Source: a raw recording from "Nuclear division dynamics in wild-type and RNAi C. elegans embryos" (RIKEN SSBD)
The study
A collection of 3D time-lapse recordings of early C. elegans embryos, either wild type (N2) or with one gene silenced by RNAi, made to measure nuclear division dynamics.

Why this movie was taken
It is one recording of many, not chosen for what it shows, and may be uneventful. The embryo was filmed after RNAi of T20H4.5; the record does not say what this gene does. The imaging is label-free DIC, so there are no fluorescent markers, and grey levels reflect optical relief and texture. The six panels (two rows of three) are six focal planes of the same embryo, 3.5 µm apart, in reading order; a nucleus can pass from one panel to the next, and one object may appear in neighbouring panels. Scale 0.158 µm per pixel. Frames are 40 s apart, 180 in all, from 0 to 119.3 min of recording; time since fertilisation is not recorded. Anterior is not marked. Each frame was shrunk and divided by its median brightness, so overall brightness changes are not meaningful. 26 frames are missing and appear black; events there cannot be seen.

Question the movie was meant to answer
When and where do nuclei divide in this RNAi-treated embryo, and how does this compare with wild type?

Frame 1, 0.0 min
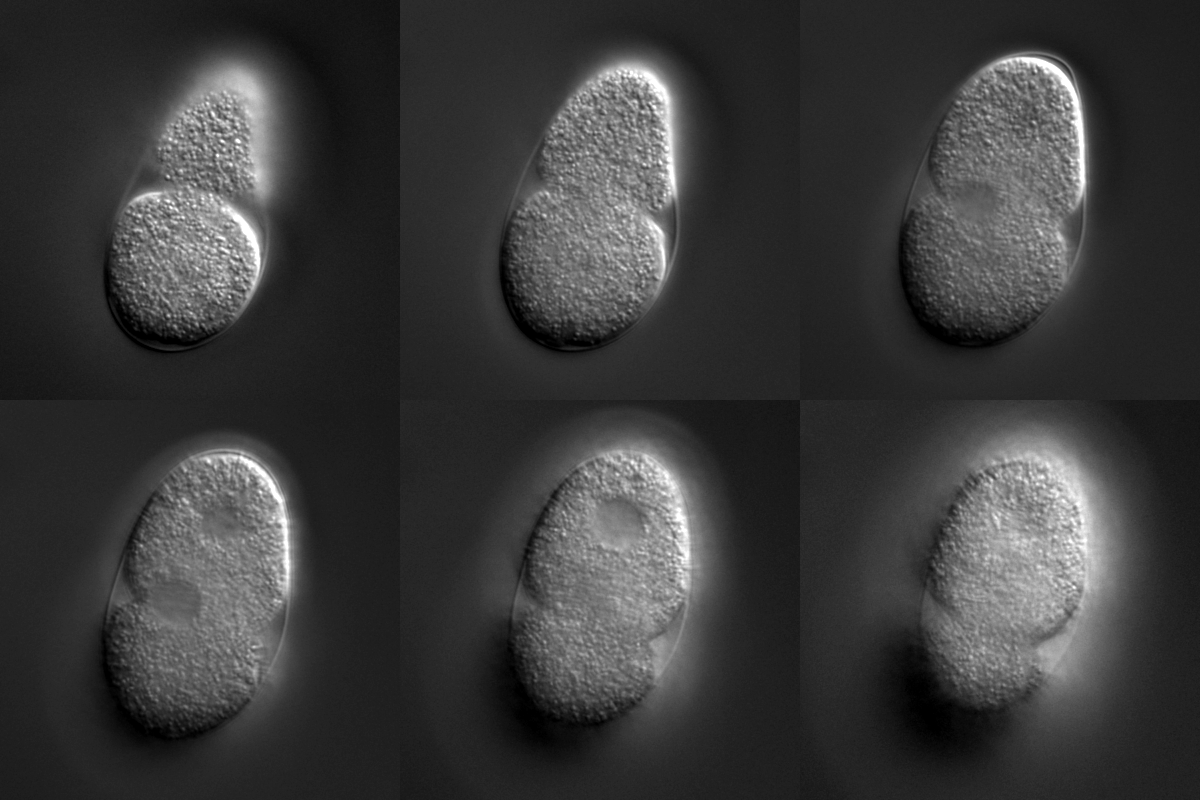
This is a one-cell *C. elegans* embryo inside its eggshell, with yolk granules giving the cytoplasm its rough DIC texture and nuclei showing as smooth, granule-free discs. In wild type, the sperm centrosomes cue cortical actomyosin to flow anteriorly, polarising the zygote and often raising a transient pseudocleavage furrow. Microtubules then bring the maternal pronucleus to the paternal one, and the spindle shifts posteriorly to divide the zygote into a larger AB and a smaller P1, which divide asynchronously.

The embryo is probably in pseudocleavage now. The cortex is deeply constricted near mid-length, yet the granular cytoplasm runs through the waist in the middle planes without a complete membrane between the halves. One nucleus lies at the notch and the other nearer the narrower end. The simplest reading is a maternal pronucleus crossing the furrow toward the paternal one, which would make the narrower end posterior. Abortive cytokinesis leaving two nuclei in one cell could look similar; pronuclear meeting would decide.

The experiment asks whether losing T20H4.5 alters division timing, position or order. The gene encodes a subunit of mitochondrial respiratory complex I, and its RNAi causes partial embryonic lethality [PMC4463008]. A weaker energy supply could plausibly slow the cell cycles.

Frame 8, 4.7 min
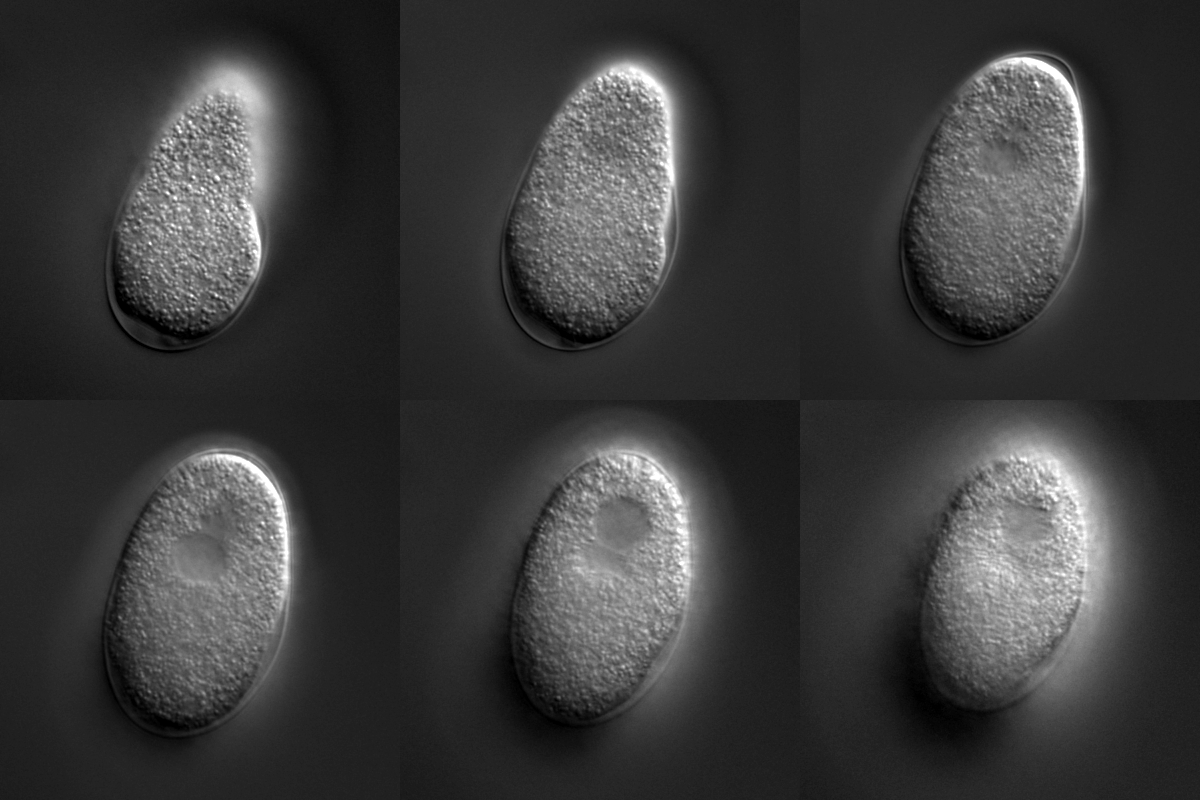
The pronuclei have met, which supports pseudocleavage over abortive cytokinesis and makes the narrower end posterior. The presumed maternal pronucleus leaves the notch and moves toward its partner, covering most of the distance within the first minute or two, and the two now lie side by side in adjacent focal planes. The paternal one stays nearly in place. In wild type, dynein carries the maternal pronucleus along microtubules from the sperm centrosomes, so fast, directed travel here suggests that machinery works despite the RNAi.

The furrow relaxes over the same minutes, disappearing first from the middle planes and leaving only a shallow dent in the first. No membrane closes, so this remains one cell. Cortical actomyosin tension is probably dropping as polarising flow ends. A gap opens between cell and eggshell at the anterior end as the furrow clefts fill out, probably because perivitelline fluid is redistributed.

Both pronuclei keep smooth outlines, so nuclear envelope breakdown has not visibly begun. The pair still sits posteriorly; centration and rotation should come next.

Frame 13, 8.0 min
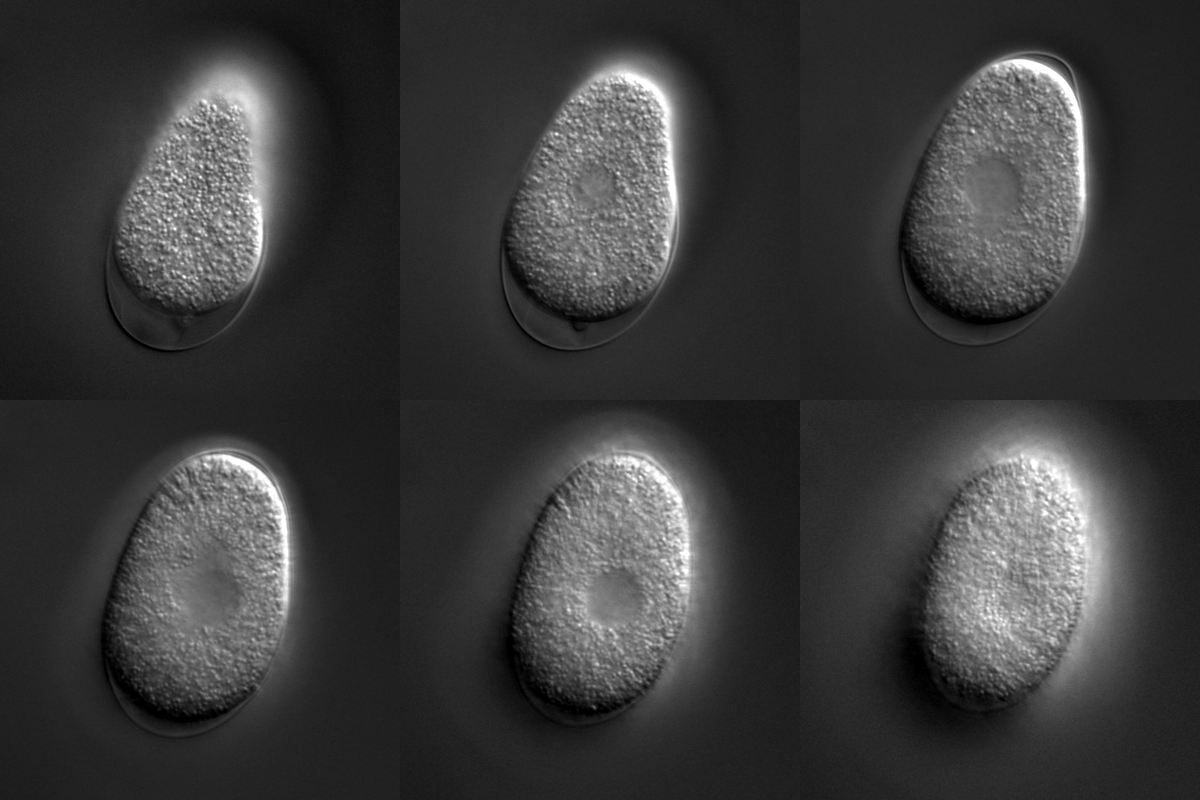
The zygote is centring and rotating its paired pronuclei, placing the future spindle where it can divide the cell along its long axis. The pair moves anteriorly from the posterior half to about mid-length, fastest between 5.3 and 6.7 min and slower as it nears the middle. The formerly posterior pronucleus travels farther. The two began roughly one ahead of the other and now lie largely one above the other in depth, one in the second and third planes, the other in the fourth and fifth. In wild type, dynein pulling on astral microtubules drives this move, and this turn would bring the centrosomes onto the anterior–posterior axis. The asters are not clearly resolved here, so that alignment is inferred.

The residual furrow nearly smooths away while the anterior perivitelline gap enlarges, mostly by 6.7 min. A small body in that gap is probably a polar body, supporting the assigned polarity. Both pronuclei remain recognisable, so envelope breakdown is not yet evident.

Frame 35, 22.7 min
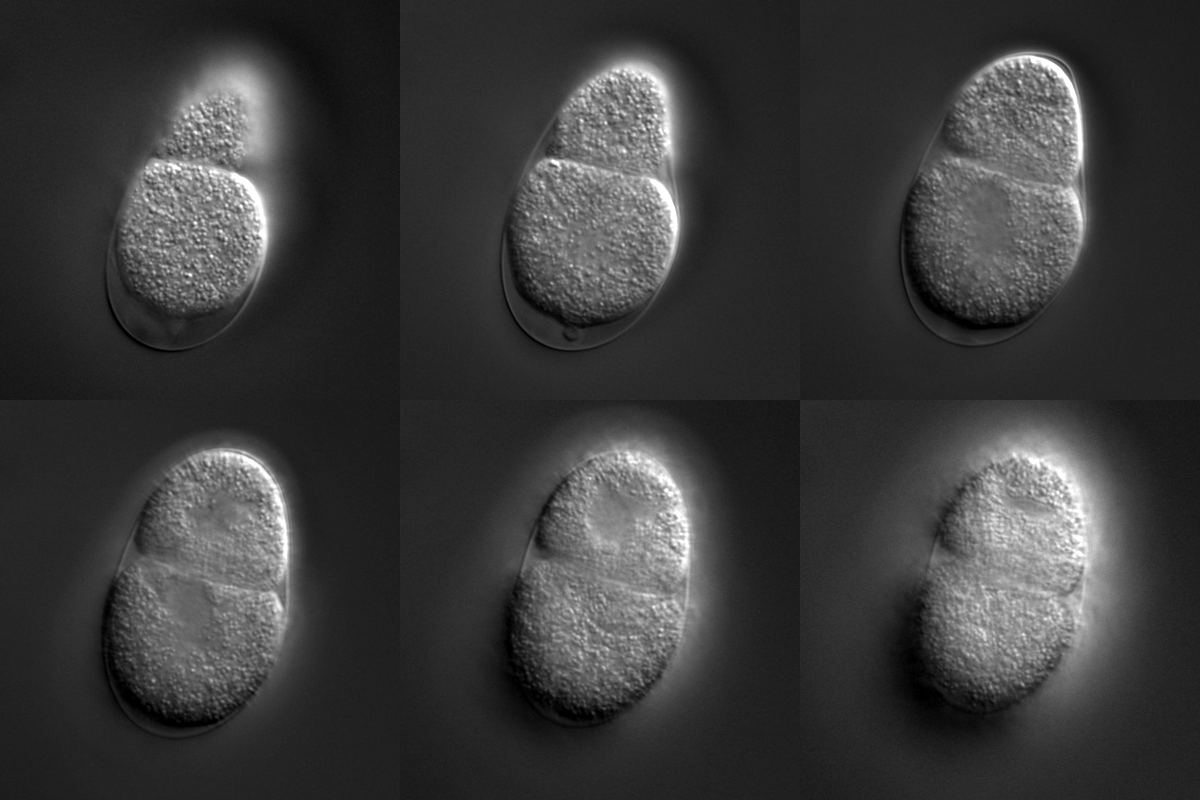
The zygote has completed its first mitosis and split into a large anterior AB and a smaller posterior P1. Both pronuclei are still distinct at 10.7 min, soften at 11.3 min and have lost their outlines by 12.0 min, so nuclear envelope breakdown falls at about 11–12 min.

By 15.3 min, clear zones that are probably the spindle poles lie toward opposite ends, the posterior one in a deeper plane. The spindle therefore ran along the long axis with a tilt in depth, supporting the inferred rotation. The cortex is just beginning to indent. By 18.7 min a membrane crosses most planes closer to the narrow end, confirming it as posterior. In wild type, stronger cortical pulling on the posterior aster displaces the spindle this way, and an actomyosin ring then cuts through its midzone.

By 22.7 min P1 shows a rounded nucleus, while AB's clear area is less regular, so reassembly is under way. Polarity and cytokinesis look intact. The zygote takes about 3.3 min from envelope loss to its first indentation, against roughly 2–2.7 min in two wild-type embryos of this collection, so mitosis itself is at most mildly slow.

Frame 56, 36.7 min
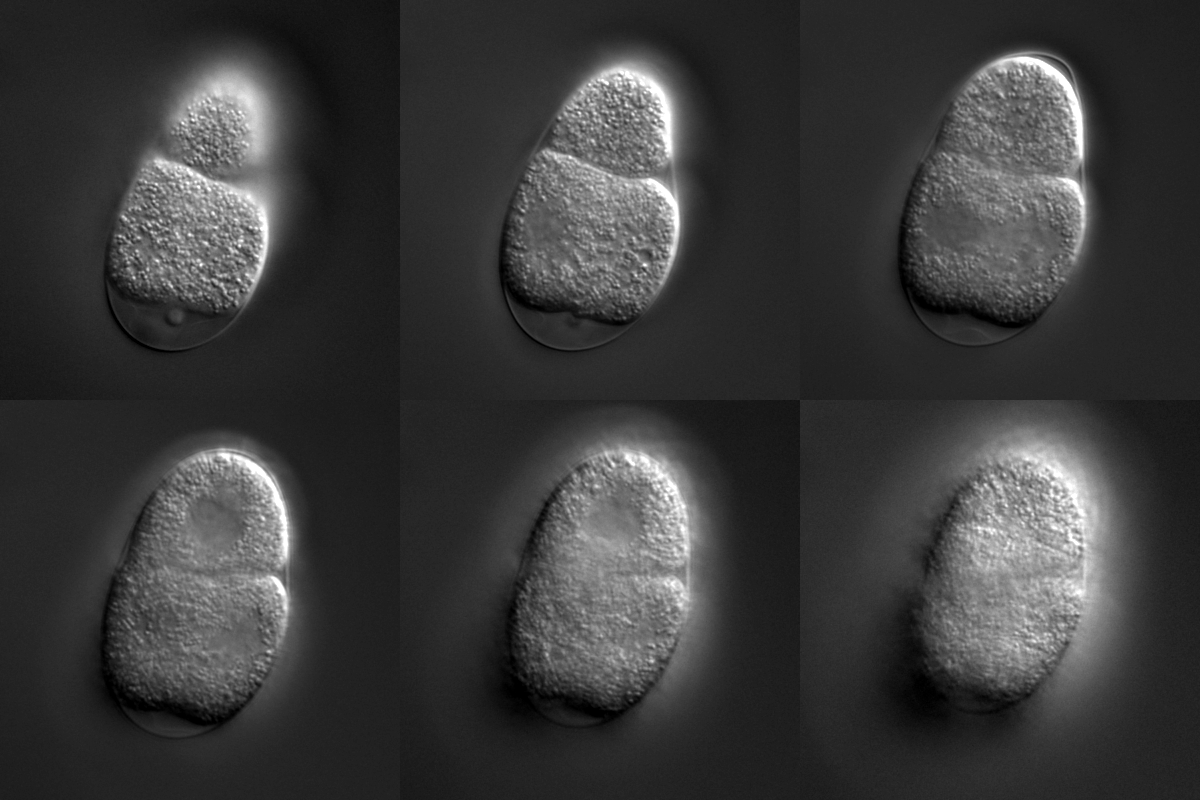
AB has entered its second division ahead of P1, the order expected in wild type. Both cells first spend interphase rebuilding their nuclei. AB's irregular clear area becomes a round nucleus by about 25–27 min and enlarges until 32.0 min, consistent with nuclear import.

AB's nucleus still has a crisp rim at 32.0 min, is losing it by 33.3 min, and is a tilted clear zone spread over several planes by 34.7 min, so its envelope probably breaks down around 33 min and a spindle follows. By 36.7 min a broad clear band crosses AB, its two ends in different planes, probably a late-mitotic spindle lying transversely and tilted in depth. The cortex dips at AB's anterior end, between the presumed poles, where astral and midzone signals would concentrate contractile actomyosin. Cleavage is starting, but no membrane divides AB yet.

P1 keeps a round nucleus, so the asynchrony inherited from polarity survives. About 21 min separates the first furrow from this one, against 14–15 min in two wild-type embryos of the same collection. AB's cycle is therefore about one and a half times as long, although temperature is unrecorded.

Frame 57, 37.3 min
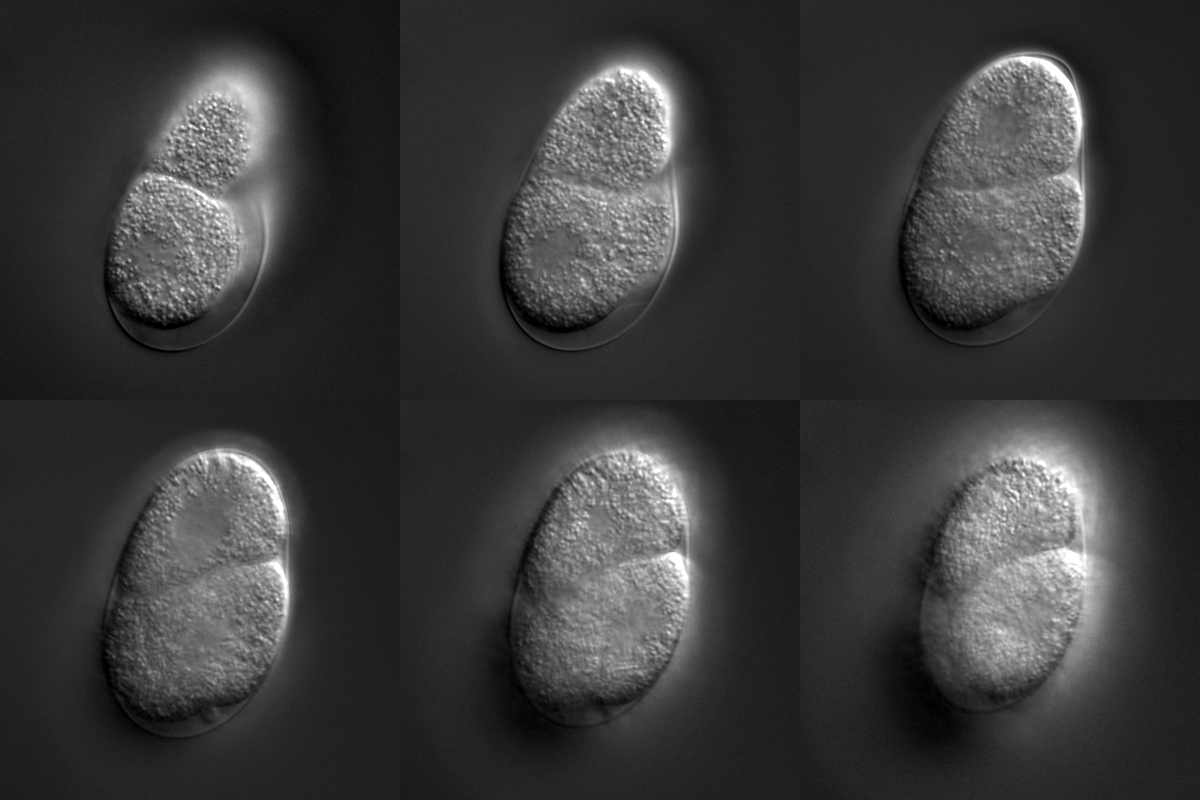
AB is probably elongating and cleaving along an axis that tilts steeply in depth, so its two future daughters are being pushed to different levels inside the rigid eggshell. Within 40 s, AB's uppermost profile shrinks from a broad block to a rounded lobe on one side, opening perivitelline space beside it. One clear zone stays in the upper planes on that side and the other lies deeper on the opposite side, so the presumed spindle poles are now skewed in depth. In wild type, AB's spindle also skews in anaphase as the cell lengthens against the shell. The anterior dip has flattened in the upper planes, and no complete membrane yet separates the daughters.

The two cells are probably rolling together as well. The AB–P1 boundary tilts in the deeper planes, and P1's nucleus shifts about one plane shallower in the same 40 s. That displacement explains most of the change in P1's clear area. P1's nucleus remains disc-like, but its outline is softening, so envelope breakdown is probably near, trailing AB's by several minutes.

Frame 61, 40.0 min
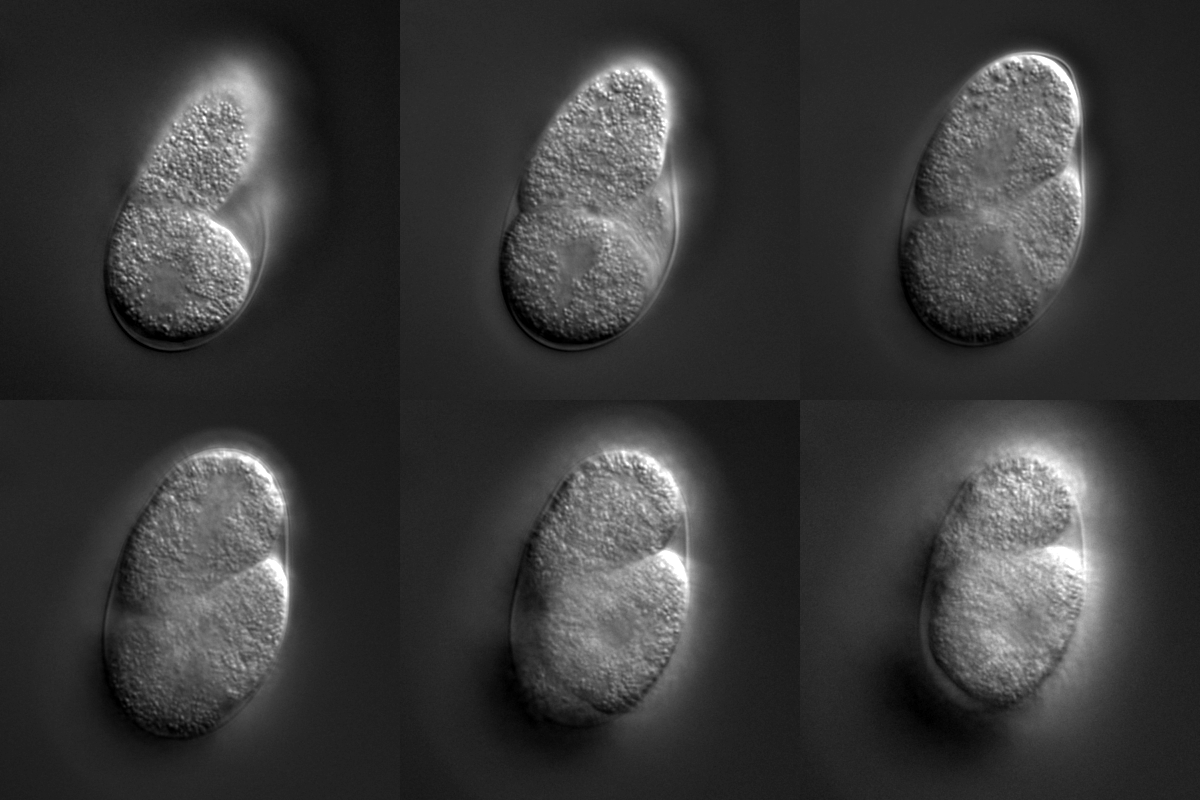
AB is finishing cytokinesis, and its two daughters are settling at different depths. By 38.0 min separate rounded profiles occupy the shallow and deep planes. By 40.0 min an oblique boundary separates them in the third plane, supporting the inferred depth-skewed division, though DIC cannot show whether abscission is complete. The shallower daughter has moved into the anterior perivitelline gap and is probably ABa. The deeper one, lying broadly against P1, is probably ABp. Each contains a granule-poor centre that likely marks a re-forming nucleus.

P1 is now in mitosis. Its compact clear area at 38.0 min stretches by 39.3 min into a diffuse band roughly along the embryo's long axis, probably an assembled spindle, so its envelope broke down in between. In wild type, dynein-dependent rotation of P1's centrosomes sets this axis, which lets fate determinants be divided unequally. P1 extends farther along AB's daughters in the shallow planes, but no cleavage furrow is clear yet. Division order and axis therefore still look wild type.

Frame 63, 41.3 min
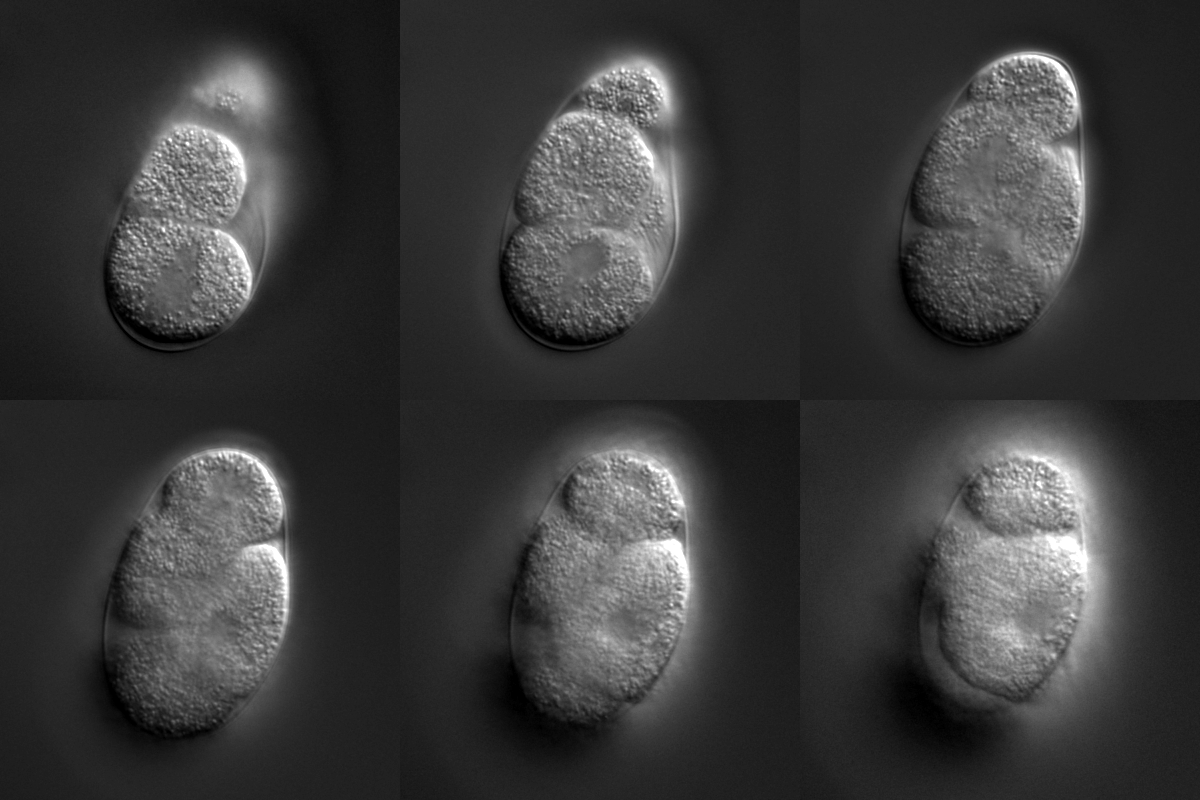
P1 is dividing unequally, cleaving toward its posterior end to leave a small presumptive P2 and a larger presumptive EMS. Its cortex first indents at 40.7 min. By 41.3 min a boundary sets P2 apart in the shallowest two and deepest two planes, while cytoplasm still appears continuous in the middle planes, so the contractile ring is probably closing around the spindle midzone. Clear zones in both halves, slightly offset in depth, support the lengthwise spindle inferred earlier. In wild type, PAR polarity biases cortical pulling to place P1's spindle posteriorly, keeping germline determinants in P2.

P1's furrow follows AB's first dip by about 4–5 min, so asynchrony persists. In two wild-type embryos of this collection the lag is only about 1–3 min, so P1 appears delayed even beyond the general slowing. ABa's irregular clear area becomes more compact and rounded, consistent with nuclear reassembly.

EMS lies between ABa and P2, while ABp abuts P2 in the deeper planes. In wild type, these contacts let P2 signal to ABp through Notch and to EMS through Wnt; signalling itself is not visible here.

